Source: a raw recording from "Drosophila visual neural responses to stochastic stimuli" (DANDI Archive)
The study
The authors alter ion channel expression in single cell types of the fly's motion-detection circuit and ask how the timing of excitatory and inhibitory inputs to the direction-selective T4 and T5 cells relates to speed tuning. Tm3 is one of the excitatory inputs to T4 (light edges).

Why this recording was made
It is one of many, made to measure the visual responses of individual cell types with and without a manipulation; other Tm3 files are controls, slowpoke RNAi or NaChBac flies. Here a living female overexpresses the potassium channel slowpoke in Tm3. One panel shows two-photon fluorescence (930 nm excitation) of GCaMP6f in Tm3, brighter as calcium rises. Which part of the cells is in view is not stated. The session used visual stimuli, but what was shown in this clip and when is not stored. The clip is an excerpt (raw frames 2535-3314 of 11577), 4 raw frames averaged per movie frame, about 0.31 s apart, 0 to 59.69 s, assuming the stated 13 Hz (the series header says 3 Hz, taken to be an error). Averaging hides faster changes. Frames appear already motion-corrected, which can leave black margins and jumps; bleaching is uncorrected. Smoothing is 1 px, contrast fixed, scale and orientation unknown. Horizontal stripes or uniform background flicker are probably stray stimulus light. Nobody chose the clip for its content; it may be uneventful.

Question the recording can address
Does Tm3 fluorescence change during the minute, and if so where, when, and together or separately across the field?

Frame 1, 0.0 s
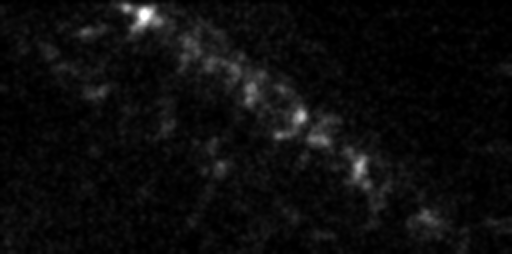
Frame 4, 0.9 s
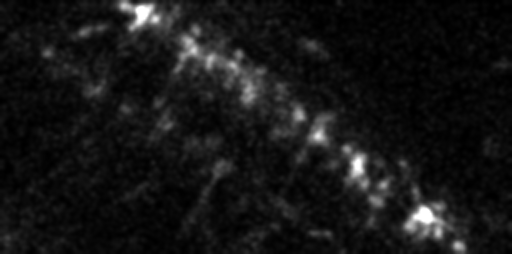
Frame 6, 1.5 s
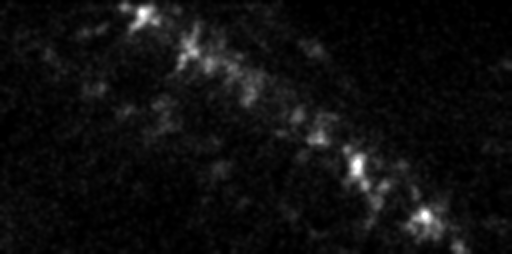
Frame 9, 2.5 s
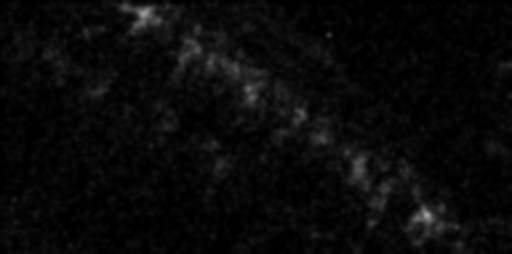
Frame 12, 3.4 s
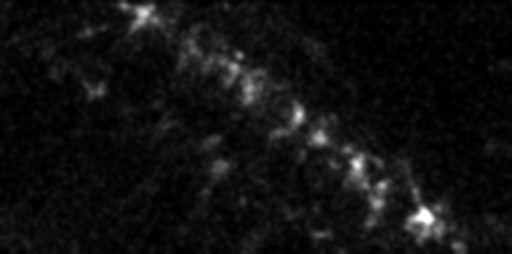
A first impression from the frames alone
The two ends of the Tm3 band are favoured in opposite halves of a roughly 10 s cycle. Seen: the cluster is active for about 5 s and weak for about 5 s, six times, while the opposite end peaks mostly in the cluster's quiet phases (about 7, 17, 27, 36.5, 47.7 and 57.5 s). At 16.9 s and 57.8 s one end is saturated and the other weak; at 13.5 s and 52.6 s the cluster is strong. Inference: a stimulus reaches different visual neighbourhoods in turn, or it drives responses of opposite sign at the two ends. The second option would be unexpected for a cell known as an ON cell.

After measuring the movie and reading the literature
Ten-second stimulus cycle splits two Tm3 ends
In one fly, one end of a strip of visual neurons brightened for about five of every ten seconds in six of six cycles, on a stimulus clock shared with other flies, while the other end was about a quarter dimmer in that phase, for a reason not tested here.

What cannot be settled comes first. Why one end dims needs receptive-field maps, the stimulus log and a calcium-insensitive signal, and none exists here. The dimming is in one fly of six.

What is seen is firm. In this slowpoke-overexpressing fly, one end of a band of Tm3 arbors is bright for about 5 s and dim for about 5 s in six of six cycles, 2.58 to 1. The opposite swelling is lower in that phase in six of six cycles, but only 0.77 to 1 (p = 0.004). The arbors between are neutral on average, so this is a gradient with one strong end and one weak one.

The cycle is the experiment's. All five other flies show it. The equal-length recordings share one clock, which this fly's cluster meets within 0.33 s (joint chance 0.00025). In both pairs of clips that overlap in session time, fast fluctuations match between flies (0.72 and 0.64, p = 0.003 each), although the second match depends partly on epoch edges. I infer alternating strong and weak stochastic stimulation.

The shared clock shows that the cluster behaves as Tm3 usually does here, and that the swelling is the exception. The first reader's option of opposite contrast sign is unlikely: inside the strong phase the ends fluctuate together in six of six cycles (r = 0.61). A stimulus visiting two places in turn fits poorly with whole fields being driven in four other flies.

My leading account, at 45%, is that the swelling's arbors are weakly driven and held down by the stimulated surround. Several results count against it or leave it open. The swelling is not silent in the strong phase. Its post-stimulus rise, six of six, loses significance when the choice of window is allowed for (p = 0.16). It does not match the other fly's sequence near zero lag. Absence in other flies is informative in only three of five. Contrast gain and out-of-plane motion remain live rivals.

Processing: fixed contrast cannot create a cycle shared by flies with opposite signs at two ends. It saturates the swelling at its peaks, but unsaturated pixels agree. Averaging four frames hides lags under 0.31 s. The excerpt gives six cycles only. Prior motion correction leaves small shifts but cannot correct focus.

The nearest paper opened, PMC10256145, already shows a stochastic surround reducing Tm3 responses to 48%. What is left is a weak lowering of mean signal at one end in one fly. The source paper could not be opened.

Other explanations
1) Contrast-dependent gain or adaptation at A, which is on the screen. For: same-sign fast events with B in the high phase (0.61, 6 of 6). Against: four other flies' Tm3 tissue rises in the high phase, with no opposite pixels, though only two of those four could have shown a weak one well. About 22%.
2) The stimulus visits two places in turn. For: alternation. Against: the strong phase drives whole fields in four other flies, and A has no matching 5 s plateau. About 10%.
3) Opposite contrast polarity at A. Against: positive, zero-lag fast correlation (peak 0.42 at lag 0; 0.61 in the high phase); limited by 0.31 s averaging and by any shared out-of-plane motion. About 5%.
4) Stimulus-locked out-of-plane motion. Against: spatial pattern kept (0.98) and small in-plane shifts. Not excluded for A. About 12%.
5) Stray light. Background fluctuates with the sequence (r = 0.39, p = 0.003), but its fast SD is 0.5 against 29 for A, and its high/low means are equal. About 1%.
6) Labelled cells other than Tm3 at A: untestable, about 5%.

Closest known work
Nearest: PMC10256145 (opened, passages). Tm3 GCaMP6f in layer M10; a stochastic surround cuts the response to a centre step to 48%, a moving grating to 24%. Same: cell type, indicator, suppression by dynamic surround contrast. Different: mapped receptive fields, unmanipulated flies, an evoked response rather than ongoing signal. Left as new: only a lower mean signal at one end of one fly's band during the strong phase. It cites Drews 2020 (normalisation) and Matulis 2020 (contrast adaptation), neither opened.
PMC6823504 (opened): Mi1 voltage under full-field binary flicker at 120 Hz, imaged at about 13 Hz; no 5 s alternation in the passages read.
PMC8371135 (opened): centre-surround and opponent signals in Tm9 and CT1, not Tm3.
PMC7655108 and PMC13211874 (opened, searched words not matched).

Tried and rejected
- In-plane drift, saturation and background flicker: too small.
- Rhythm internal to the fly: rejected by the shared clock (0.00025) and 2 of 2 matching pairs.
- Genotype effect: the cycle is in all genotypes; opposite end absent in slo 2861, but slo 3075 lacks power.
- Rebound as a separate event: not established (p = 0.16 window-corrected). Other movies show none: post-offset above high in at most 1.2% of pixels in four, 18% in the control, 51% here.
- A matches the other fly's sequence only at an implausible lag of about 3.9 s (r = 0.46, p = 0.03); its bouton r = 0.55, p = 0.01 within the 4 s scan but 0.09 near zero lag. Unexplained.
- B's match does not hold in low-epoch interiors (-0.19), while R5 and R6 give 0.70 and 0.69 there on 37 points, perhaps shared decay. Pair 2861/3075 falls to 0.24 in high-epoch interiors, so part of its 0.64 comes from epoch edges.

